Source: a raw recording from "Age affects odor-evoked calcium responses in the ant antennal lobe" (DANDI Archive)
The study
The authors image odour responses in the antennal lobe of living clonal raider ants (Ooceraea biroi) and ask whether odour coding differs between ants about two weeks old (nurse-like) and two months old (forager-like). Ants received five general odorants and two alarm pheromones, at 3% or 48% in paraffin oil, or the oil alone.

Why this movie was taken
It is one trial of that collection, not chosen for what it shows: a 20-day-old worker from the younger group, given 48% ethylpyrazine, a general odorant, triggered from 2.4 to 7.4 s. GCaMP6s in Orco-positive olfactory sensory neurons reports calcium in their axons in the glomeruli. Right antennal lobe; up is lateral, right anterior, though the picture may be rotated or mirrored. Top row: mean of 4 planes, 25-70 µm deep; bottom: mean of 4 planes, 85-130 µm. Left: fluorescence, contrast fixed separately per row. Right: dF/F against the first 3 volumes (dark grey no change, brighter a rise, black a fall). Two-photon, 40 volumes 1.21 s apart, 0 to 47.18 s; pixels 0.385 µm. Only 8 of 33 planes are used, so some glomeruli are missed. Planes were aligned in x and y only; depth shifts can cause flicker or lobe-wide mottling, and bleaching is uncorrected.

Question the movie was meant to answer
Does calcium change in the antennal lobe around the ethylpyrazine stimulus, and if so where, when and in which direction?

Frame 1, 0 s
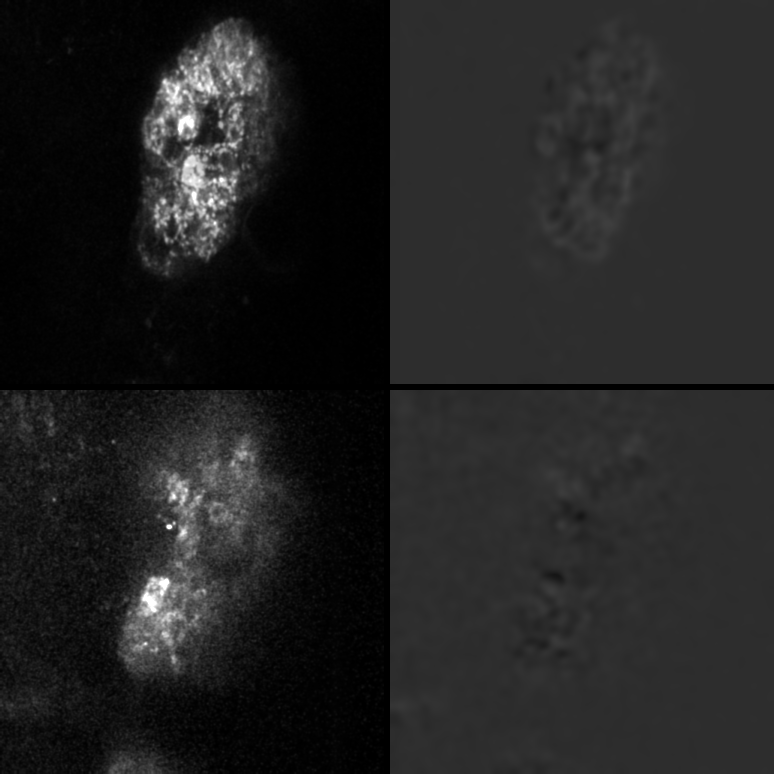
The antennal lobe is the ant's first olfactory relay. Sensory neurons in the antenna send their axons here, and in insects generally, axons of neurons sharing a receptor converge on the same glomerulus, where they excite projection neurons and local interneurons. Orco is the co-receptor that odorant receptors need to work, so GCaMP6s here reports calcium in the input axons, not in the neurons they contact. An odour that activates certain receptors should raise calcium in the matching glomeruli, while local inhibition could suppress release from others. The trial asks which axons, if any, respond to concentrated ethylpyrazine in a young, nurse-like worker.

At present the lobe is at rest, before the stimulus. The shallow planes show densely packed, granular axon terminals, with two compact clusters standing out near the middle. In the deeper planes labelled terminals are sparser and blurrier, with one bright cluster in the medial part. These bright spots could reflect higher resting calcium, denser axons or more indicator, so they do not identify active glomeruli. The dark gap within the shallow lobe simply has little labelled axon. dF/F is nearly flat, with only faint mottling that follows the tissue texture, as small movements would produce; since this volume is part of its own baseline, little change is expected.

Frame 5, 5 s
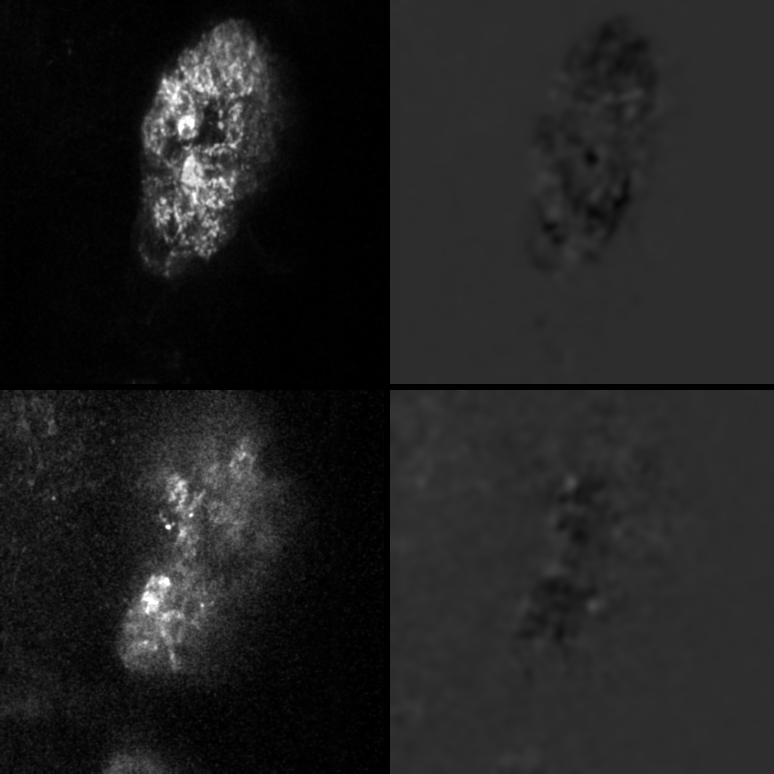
No sensory axons show a clear calcium rise about 2.6 s after the odour was triggered. No glomerulus-sized patch brightens in dF/F in either depth range, so these planes hold no sign yet of axons strongly excited by ethylpyrazine. The odour may have been at the antenna only briefly, since the trigger time does not include its travel.

Instead, GCaMP6s signal falls weakly and patchily across the lobe, building over the last two volumes. The fall is strongest at the lateral end and along the anteromedial edge of the shallow lobe, and in the medial and central clusters of the deeper planes. Presynaptic inhibition by local interneurons could lower axonal calcium this broadly, but a small depth shift, perhaps with bleaching, is at least as likely: the dark patches are mixed with faint bright ones, and fine axon texture has changed slightly, including a small deep ring that has faded. A tiny bright spot beside the medial deep cluster is too small and isolated to call a response.

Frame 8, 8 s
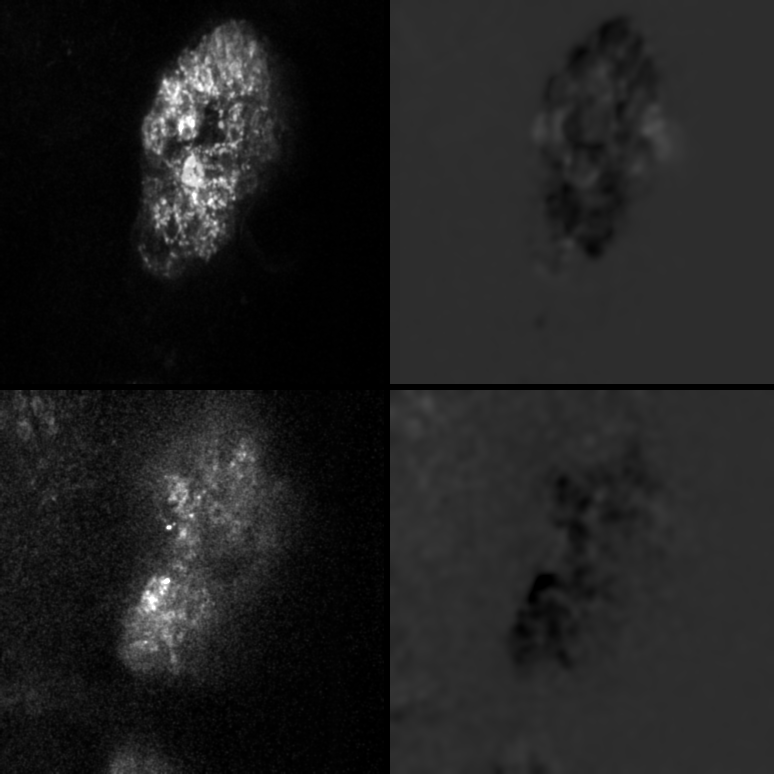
Axons entering particular glomeruli now begin to respond: two opposite changes are visible just after the odour trigger ended, a broad shallow fall and a local rise. The rise sits at the middle of the anterior edge of the shallow lobe, about the size of a glomerulus. It started near 6 s, still within the trigger period, and has grown in every volume to about 15% above baseline at its centre. A second site on the posterior edge has just turned upward, from slightly below baseline to about 9% above. Both places begin to rise at nearly the same delay in another ethylpyrazine trial of this ant, so Orco-positive axons excited by the odour are the likely source; accidental movement would be less likely to repeat so closely.

GCaMP6s signal falls by about 7% across the shallow lobe and also in the deep clusters, most sharply in a crescent along the lateral rim of the medial deep cluster. The shallow lobe dims similarly when the same ant is given an alarm pheromone, so bleaching probably supplies much of the smooth part there, while the patchy part, with its changed axon texture, suggests depth movement. Inhibition of the terminals is not needed to explain the fall, though it is not excluded. The tiny deep bright spot has faded.

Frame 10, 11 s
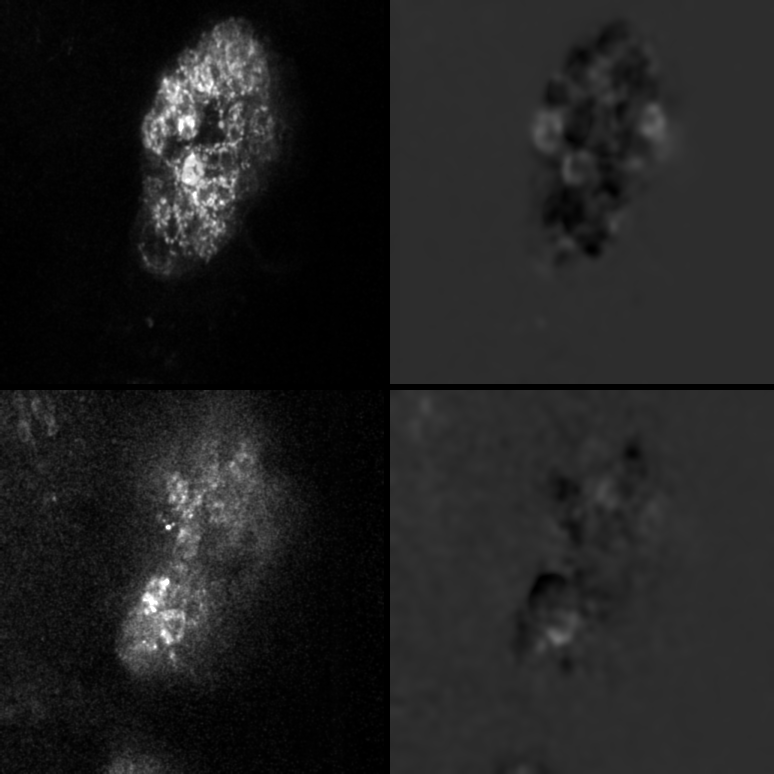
Several glomerular inputs are now active together, still growing about 3.5 s after the trigger ended. In the shallow lobe, the anterior-edge axons reach about 24% above baseline and the posterior ones about 19%, the latter as a distinct ring. A fainter ring surrounds the bright cluster near the middle. In the deep medial cluster, axons jump from 13% below baseline to 28% above within about 2.5 s, drawing a ring. All four sites also rise in another ethylpyrazine trial of this ant, and the map of shallow changes at onset is similar in the two trials, so odour-driven calcium is now the better reading. In honeybees, axons from one class of antennal sensilla are mainly restricted to the outer region of a glomerulus (PMC4148592), so rings fit input to single glomeruli.

Movement in depth still contributes, because a shell sliding into the plane would also draw a ring: the deep medial ring sharpens abruptly in fluorescence, next to a crescent that has fallen. Small rises also appear in the lateral part of the deep lobe, but they are too weak to call responses. The shallow lobe as a whole stays about 8% down.

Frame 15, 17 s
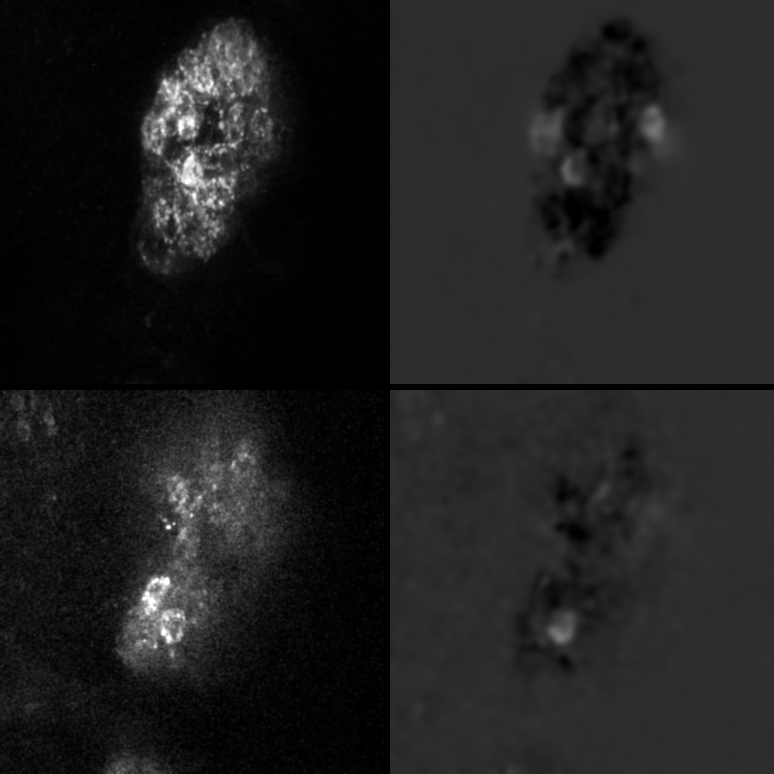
Calcium in the activated inputs is near its peak almost 10 s after the trigger ended. The anterior-edge axons stand about a third above baseline and their ring has become clearer in the fluorescence; the deep medial axons are about as high, and the posterior and central shallow sites about 17-18% above. GCaMP6s decay alone usually takes a few seconds at most. Lingering odour could keep the neurons firing, and calcium released from stores inside the terminals is another possibility: in flies, a 5 s odour raises calcium in these axon terminals for 40-90 s, with a late part that depends on such stores (PMC3226658). A new tissue depth could add a steady offset.

The shallow sites also change shape: the posterior ring is sharpest near 13 s and then blurs into a diffuse patch, while the central ring becomes a crescent. Such abrupt reshaping suggests that movement is superimposed on the response. In the deep medial cluster, the crescent of low signal largely goes by 16 s and then returns weakly, while the neighbouring rise persists and fills a glomerulus-sized spot. The shallow fall is now deepest medially; bleaching, depth drift and inhibition remain unseparated.

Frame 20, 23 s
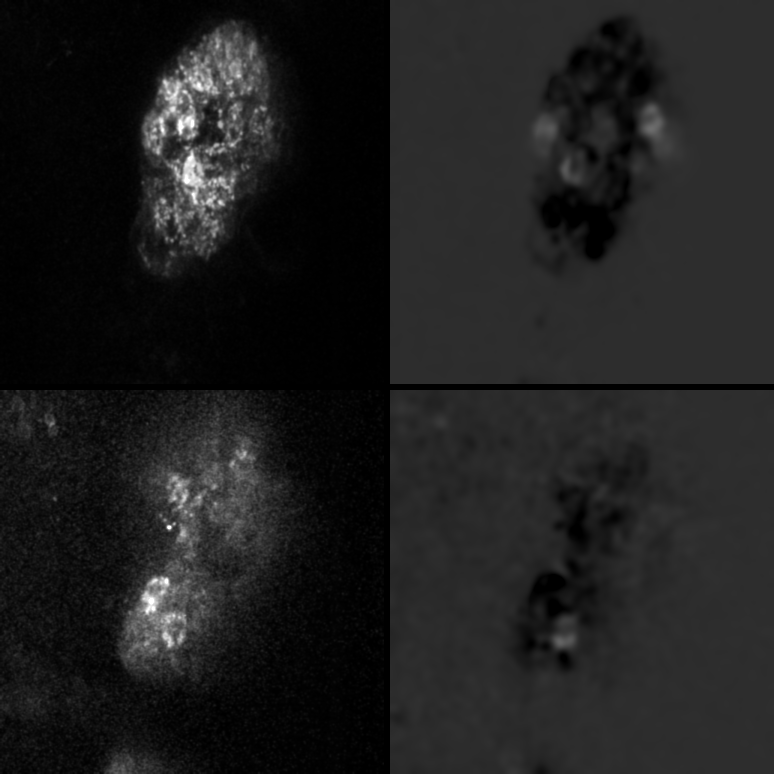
The activated inputs begin to part company almost 16 s after the trigger ended. The anterior-edge axons have barely declined, from about 33% to 29% above baseline, and the posterior ones hold near 16%, while the deep medial axons have fallen to about half their earlier rise. Each site keeps its place while its outline shifts: the posterior one tightens and spreads between neighbouring volumes, and the central crescent closes back into a ring. Calcium in a glomerulus's input axons should not reshape this way, so depth movement probably supplies the flicker. The steady part fits lingering ethylpyrazine, continued firing or slow calcium clearance in Orco-positive axons.

In the deep medial cluster the decline is uneven, dipping at 19 s and partly recovering at 21 s, while the neighbouring crescent of low signal returned by 18-19 s and has deepened. Movement probably adds these jumps to a fading response. The medial shallow fall has deepened and merged into solid, glomerulus-sized blocks. Growing this late, it fits drift or bleaching better than inhibition evoked by a brief odour, though prolonged inhibition is not excluded.

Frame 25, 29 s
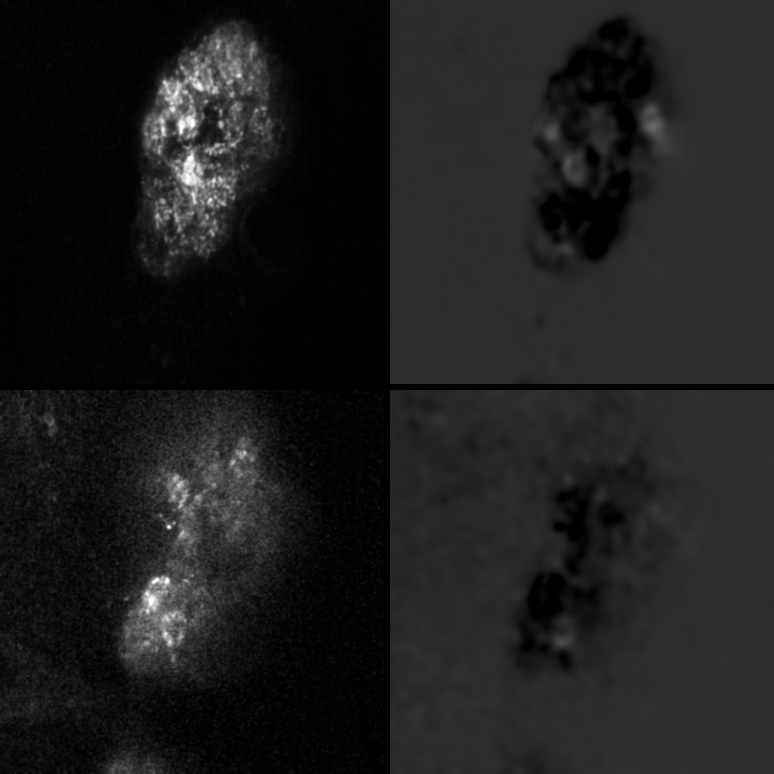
The posterior shallow input has now lost nearly all of its rise, falling from about 16% above baseline to its starting level over the last 6 s, almost 22 s after the trigger ended. The deep medial axons have likewise dropped, to about 5%. The posterior site fades over a similar time in another ethylpyrazine trial of this ant, which fits fading odour drive or calcium clearance. The anterior-edge axons behave differently: they keep their place and about 24%, so these neurons, or the odour reaching them, must be turning off more slowly. The central ring loses its brightest side, but its mean level hardly changes.

The shallow lobe as a whole is now about 19% below baseline, so bleaching or drift is pulling every site down, and an input back at its starting level may still be raised relative to its surroundings. Tissue movement remains evident: the curved outline beyond the shallow lobe is again strong. In the deep medial cluster, the crescent of low signal fills into a glomerulus-sized block by 24-25 s, while the neighbouring rise briefly sharpens into a ring before fading. The block's late growth makes drift or bleaching more likely than odour-evoked inhibition.

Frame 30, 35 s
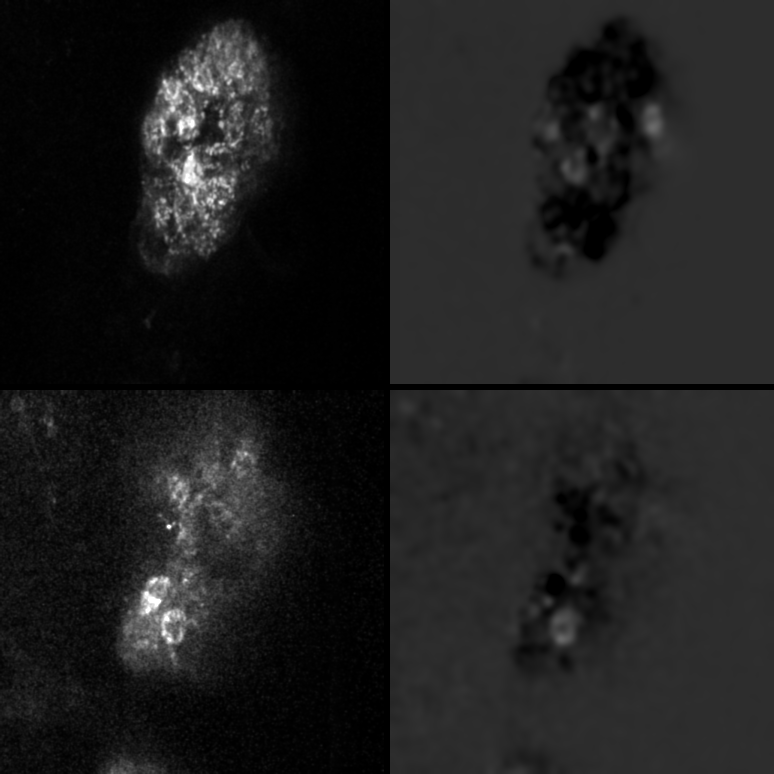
The deep medial glomeruli probably moved back toward an earlier depth, rather than receiving new odour input. Their ring of Orco-positive axons, nearly back at baseline, jumps to about 23% above it in one volume at 34 s, some 27 s after the trigger ended, while the neighbouring block of low signal recovers by about 10% and shrinks to a small spot. Fluorescence shows crisper axon shells in both glomeruli, and the deep lobe as a whole rises slightly. A simultaneous upward step in glomeruli that had been changing in opposite directions is what a shared change of focus would give. My 29 s suggestion that bleaching might explain the deep block now looks wrong, because bleached indicator would not recover this quickly. The jump does not mean that the earlier deep rise was movement too, since that one followed the odour.

In the shallow lobe, the anterior-edge axons hold steady at about 25% above baseline. The posterior site stays at its starting level apart from a faint spot, and the central ring is weakly raised. The medial and lateral falls remain, so slow drift, bleaching and prolonged inhibition are still unseparated there.

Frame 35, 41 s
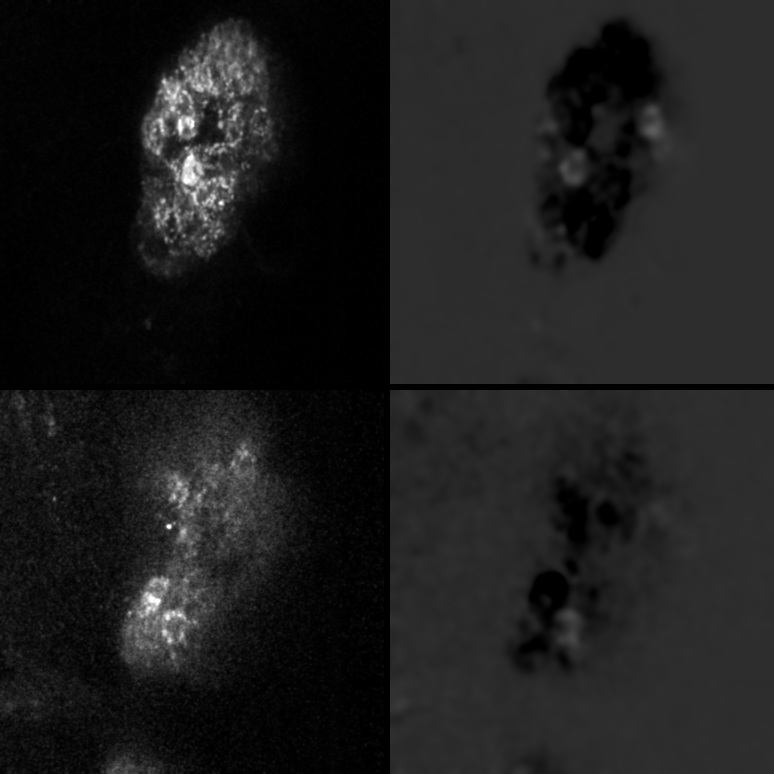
The deep medial glomeruli are probably sliding back out of the depth they regained near 34-35 s. From 36 s, the block of low signal regrows to glomerulus size while the neighbouring ring of Orco-positive axons dims from about 20% above baseline to zero and breaks up, and fluorescence shows both axon shells losing definition. With no known new odour input, movement explains these joint swings better than renewed inhibition. A compact dark spot among the deep central axons also deepens by 40-41 s, too late to tie to ethylpyrazine.

In the shallow lobe, the posterior input has almost vanished. The central ring fades near 39 s and becomes clearer again by 41 s; a response decaying after odour would not recover this way, so movement now shapes this site's signal, although its first rise followed the odour. The anterior-edge axons keep their place but have lost part of their rise, dipping to about 15% at 40 s from a peak near 33%. Bleaching could account for much of that loss, since the shallow lobe is about 22% below baseline, so 34 s after the trigger ended a remaining response and a lasting depth offset cannot be separated. The lateral fall deepens and merges, consistent with drift plus bleaching.

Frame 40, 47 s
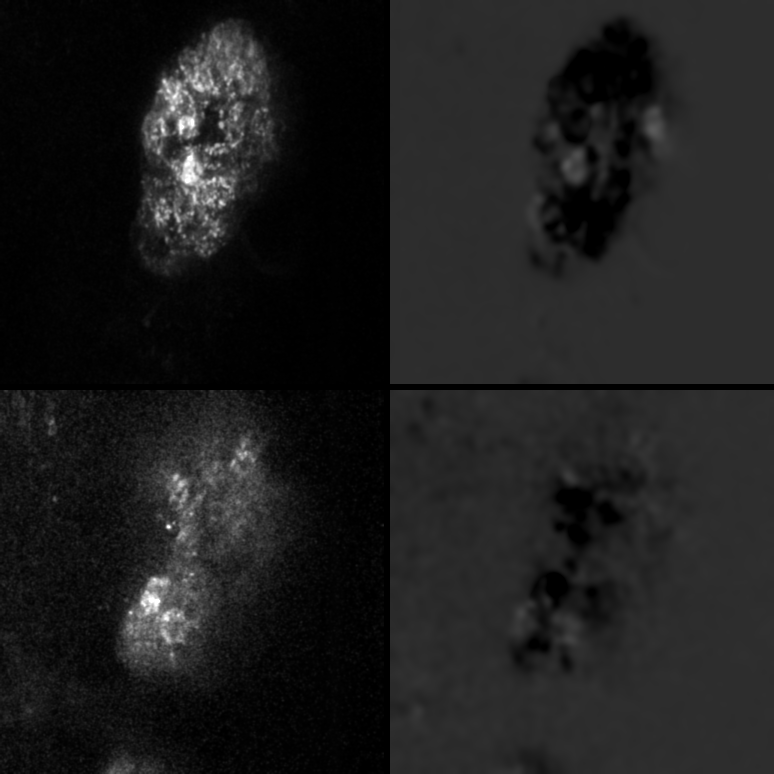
The activated inputs end the trial in different states almost 40 s after the odour trigger ended. The anterior-edge axons have levelled off at about 19% above baseline, with no further decline over the last few volumes. The posterior site lies about 7% below its starting level, the deep medial axons are back near zero and the central ring is still weakly raised. The anterior site began to rise near 6 s, kept its place and rises in another ethylpyrazine trial of this ant, so an odour response is likely there; its late plateau could still include a depth offset.

The late changes look like tissue movement. In the deep medial cluster, one ring of Orco-positive axons sharpens near 44 s and breaks up again, while the neighbouring dark block shrinks and opens into an arc. The curved outline beyond the shallow lobe is also strong at 44 s. Falls among the deep central axons ease at that moment, then return as compact blocks. Weak new rises appear along the posteromedial edge of the shallow lobe and on the posterior side of the deep medial cluster, far too late to be a simple odour response. The broad fall, about 21% in the shallow lobe, probably combines drift and bleaching; inhibition cannot be isolated here.

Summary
The ant's olfactory sensory axons carry receptor-specific signals to antennal-lobe glomeruli, where they excite projection neurons and local interneurons. GCaMP6s here reports calcium only in Orco-positive input axons. At 0 s the lobe was at rest, and by 5 s only a weak, patchy fall had appeared. From about 6 s, still within the trigger period, a glomerulus-sized site on the anterior edge of the shallow lobe began to rise. A posterior site followed by 8 s, and a central ring and a deep medial glomerulus by 10-11 s. The anterior and deep medial sites peaked about a third above baseline near 17 s, the posterior and central ones at roughly 20%. They then diverged: the posterior site was back at its starting level by 29 s, the deep medial axons had nearly lost their rise by then, and the anterior site still stood at about 19% at 47 s. The whole shallow lobe meanwhile dimmed by about 21%, probably from bleaching and drift. Depth movement reshaped the rings throughout and probably caused the deep medial jumps at 34 and 44 s.

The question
Yes, probably. Calcium rose in a few glomerular inputs: the anterior edge of the shallow lobe from about 6 s, then posterior, central and deep medial sites by 8-11 s. Another ethylpyrazine trial of the same ant shows rises at the same four places with similar timing, and two other young ants also show an anterior-edge rise. An alarm-pheromone trial of this ant shows no matching shallow pattern, although its imaged planes were somewhat offset; it does show a larger rise at about the deep medial site, so that site may not be specific to ethylpyrazine. The late levels are less certain, because movement and bleaching alter them. The broad fall keeps deepening long after the odour and occurs with other odours, so it is not good evidence of odour-evoked inhibition. No oil-only trial was compared, and unsampled planes may hold other responses.

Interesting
1. The anterior-edge axons stay raised for almost 40 s after the trigger ended, while the posterior ones fade within about 22 s. In this ant's alarm-pheromone trial, a stronger deep rise is gone by about 36 s, so the indicator itself is not simply stuck. Odour might linger at the antenna, particular receptors might keep firing, or calcium stores might prolong the signal, as in fly axon terminals (PMC3226658). Confidence is moderate for the difference and low for its cause. Oil and 3% odour trials, an odour sensor, antennal recordings and a calcium-insensitive red reference would separate these.

2. Labelled axons form hollow shells in the deep medial glomeruli, clearest at 35 s. Sensory input may occupy the outer zone, leaving the core to other neurites, as honeybee sensory axons suggest (PMC4148592). I am fairly sure of the rings in these planes, but not of the wiring. Fixed-tissue confocal or electron microscopy with synaptic and projection-neuron labels would test it.

3. The deep rings sharpen and blur in irregular swings, and a curved outline beyond the shallow lobe comes and goes too, but not in step with them. Different parts of the brain might shift differently, perhaps through muscle activity or haemolymph pressure. Movement is likely, but its cause is a guess. Registering all 33 planes in three dimensions while filming the mouthparts and recording muscles would test it.

